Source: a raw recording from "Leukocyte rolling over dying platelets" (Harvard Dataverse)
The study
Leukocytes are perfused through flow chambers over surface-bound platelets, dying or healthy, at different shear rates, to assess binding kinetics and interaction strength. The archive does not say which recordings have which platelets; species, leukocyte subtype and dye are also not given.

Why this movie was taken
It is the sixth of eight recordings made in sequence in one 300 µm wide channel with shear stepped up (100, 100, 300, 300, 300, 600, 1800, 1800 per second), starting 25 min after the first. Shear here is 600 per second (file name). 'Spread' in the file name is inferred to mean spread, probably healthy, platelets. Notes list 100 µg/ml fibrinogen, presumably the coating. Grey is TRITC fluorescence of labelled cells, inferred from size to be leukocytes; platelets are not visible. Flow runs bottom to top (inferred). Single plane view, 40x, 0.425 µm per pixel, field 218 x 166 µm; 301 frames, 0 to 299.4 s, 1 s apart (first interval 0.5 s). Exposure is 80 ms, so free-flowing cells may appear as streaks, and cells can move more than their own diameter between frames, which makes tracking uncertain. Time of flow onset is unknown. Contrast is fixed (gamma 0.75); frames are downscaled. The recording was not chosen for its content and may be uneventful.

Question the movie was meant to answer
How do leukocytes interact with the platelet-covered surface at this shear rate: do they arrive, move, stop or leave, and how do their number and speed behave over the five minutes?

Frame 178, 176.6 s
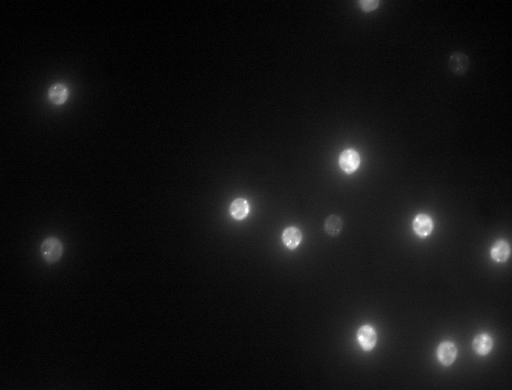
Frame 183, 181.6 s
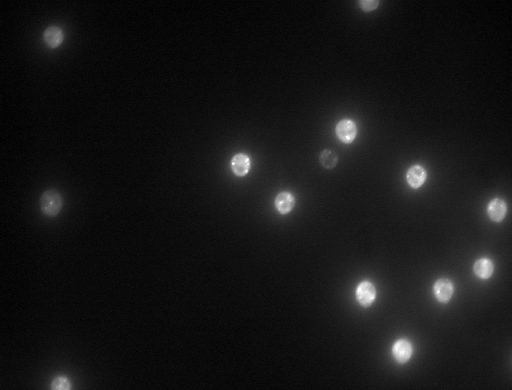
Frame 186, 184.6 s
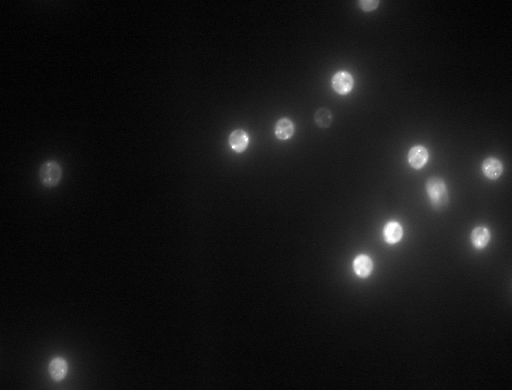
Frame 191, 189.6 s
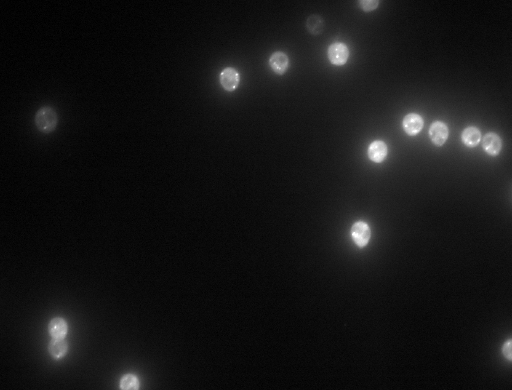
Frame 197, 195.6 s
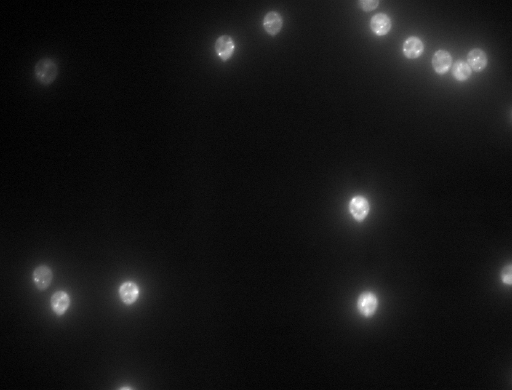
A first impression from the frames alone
Rollers caught slipping, and sometimes braked, within a single 80 ms exposure. At 172.7 and 294.4 s a roller is imaged sharply with a faint copy just upstream, and only one cell was there in the frames around 172.7 s. This suggests a hop of roughly one cell diameter that begins and ends inside one exposure. At 184.6 s a cell is smeared to about 15 µm, far less than expected for a free cell, and the same cell is compact and slow again within seconds. Inference: release and recapture can take tens of milliseconds, so the 1 s steps hide many events and single-second speeds mix pauses with hops. Such slips would be expected if very few bonds carry each cell.

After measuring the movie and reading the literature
A rolling cell slips and stops within 80 ms
Among about 3,200 images of white blood cells rolling over platelets, one clearly shows a cell slipping forward about 10 micrometres and coming to rest within a single 80 millisecond exposure, and a few others show shorter or less certain slips.

Tests that fell short come first. The fits cannot separate slip from steady glide in frame 186 or from two discrete positions in frame 296, and 12 of 580 ordinary isolated cells also improve to a ratio below 0.75, some of them overlapping pairs. The tests that would show cause, imaging tethers or bonds at 200 frames/s or faster, cannot be run here.

What survives is one clear event in 3,202 cell detections. In frame 174 a roller is sharp with a paler copy upstream; one cell is present before and after, and total light equals one cell (1.05-1.10). The best model is a glide of about 10 µm in half the exposure, then about 38 ms at rest (0.106, against 0.129 for two stops and 0.197 for a uniform glide). It beats every control (ratio 0.33; lowest control 0.39, a pair with flux 1.6) and holds under three display curves. The stop is captured; a rest before the hop is not, so 'begins and ends inside one exposure' is half right. Frame 186 is a smeared cell slowing from 26 to 3 µm/s, perhaps settling after arrival. Frame 296 is probable. Frame 301 is a second cell. Frame 74 is a further blurred cell found by the control test.

These are raw single-plane frames, so no projection or averaging made the ghost. Blending would leave a copy at the previous-frame position, and none is there. Downscaling and contrast cannot copy one cell among many.

Similar images occur in 1 of 2 movies at 300/s (one event) and at 1800/s (six named), two with the ghost downstream, like a departure. Isolated-cell blur counts are 0/357, 0/1046, 2/1441 and 74/2392. False positives, time and crowding confound that trend.

Mechanism is inference. Speeds of 100-240 µm/s are roughly a tenth of the free-cell value from textbook hydrodynamics, which suggests a partly held slip, but faster travel would be missed. The claim that 1 s steps hide many events is not shown: three slips give about 23 µm, or 34 µm with frames 74 and 76, in 256 cell-seconds of open shutter, about 0.1 µm/s against a mean of 4.6 µm/s, so 2-3% of travel. This is a lower bound, as small, long and crowded slips were poorly sampled. Bond number is untested.

The record reports none of this. Microjumps after tether breakage are published for neutrophils on P-selectin (PMC4928115; reviewed in PMC8230032). This is a platelet-surface case of a known behaviour, timed from blur.

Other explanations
Second or out-of-focus cell: true for 301; under 3% for 174 (neighbour frames, flux 1.09; true pairs give flux about 1.6). Video blending or camera lag: would put ghosts at previous-frame positions and on all movers; under 2%. Stage jerk: arrested cell and other rollers sharp; under 1%. Two discrete positions joined by a very fast free jump: worse in 174, tied in 186 and 296; about 20%. Steady fast motion through the exposure: excluded for 174, not for 186 or 74. Newly captured cell still settling: about 40% for 186, unlikely for 174 (about 3 µm in the second before). Push by a passing cell: not seen, not excluded, about 10%. Rough or patchy surface, or local flow change: not testable here.

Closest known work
PMC4928115 (opened by passages): mouse neutrophils on P-selectin at 10 dyn/cm2; each tether break gives a forward microjump (1.7 times the next step, n = 22), several breaks within about 0.5 s a very large jump. Same: sudden forward slips of rollers that keep rolling. Differs: tethers seen there, P-selectin not platelets, frame-to-frame steps. PMC8230032 (opened by passages): review; breakage at the anchor gives a sudden transient rise in rolling speed. PMC8280113 (opened by passages): tethers and slings in leukemic cells; no such jump in the passages read. PMC4474963 (abstract only): tethering model. Left as new: the platelet surface and timing the stop from blur inside one exposure.

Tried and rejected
Against the reading: frame 301 is a second cell; 12 of 580 controls pass a ratio of 0.75, so the fit alone cannot certify weak cases; models are tied for 186 and 296. Overlapping pairs posing as slips: frames 190-193 (58,330), spread5 frames 200 and 267. First dwell fit was unstable and replaced; some control fits in a check were poor or off-cell. Shape census: teardrop cells pass (101 of 1,310 above threshold). Injected half-glide slips of 5.1 and 6.8 µm were recovered at 81% and 98%, but 9.8 µm only 34% and full 9.8 µm glides 0% (smears probably meet the window edge), so long slips are not excluded. Crowded cells were not censused, and 552 of 1,132 eligible controls were not fitted.

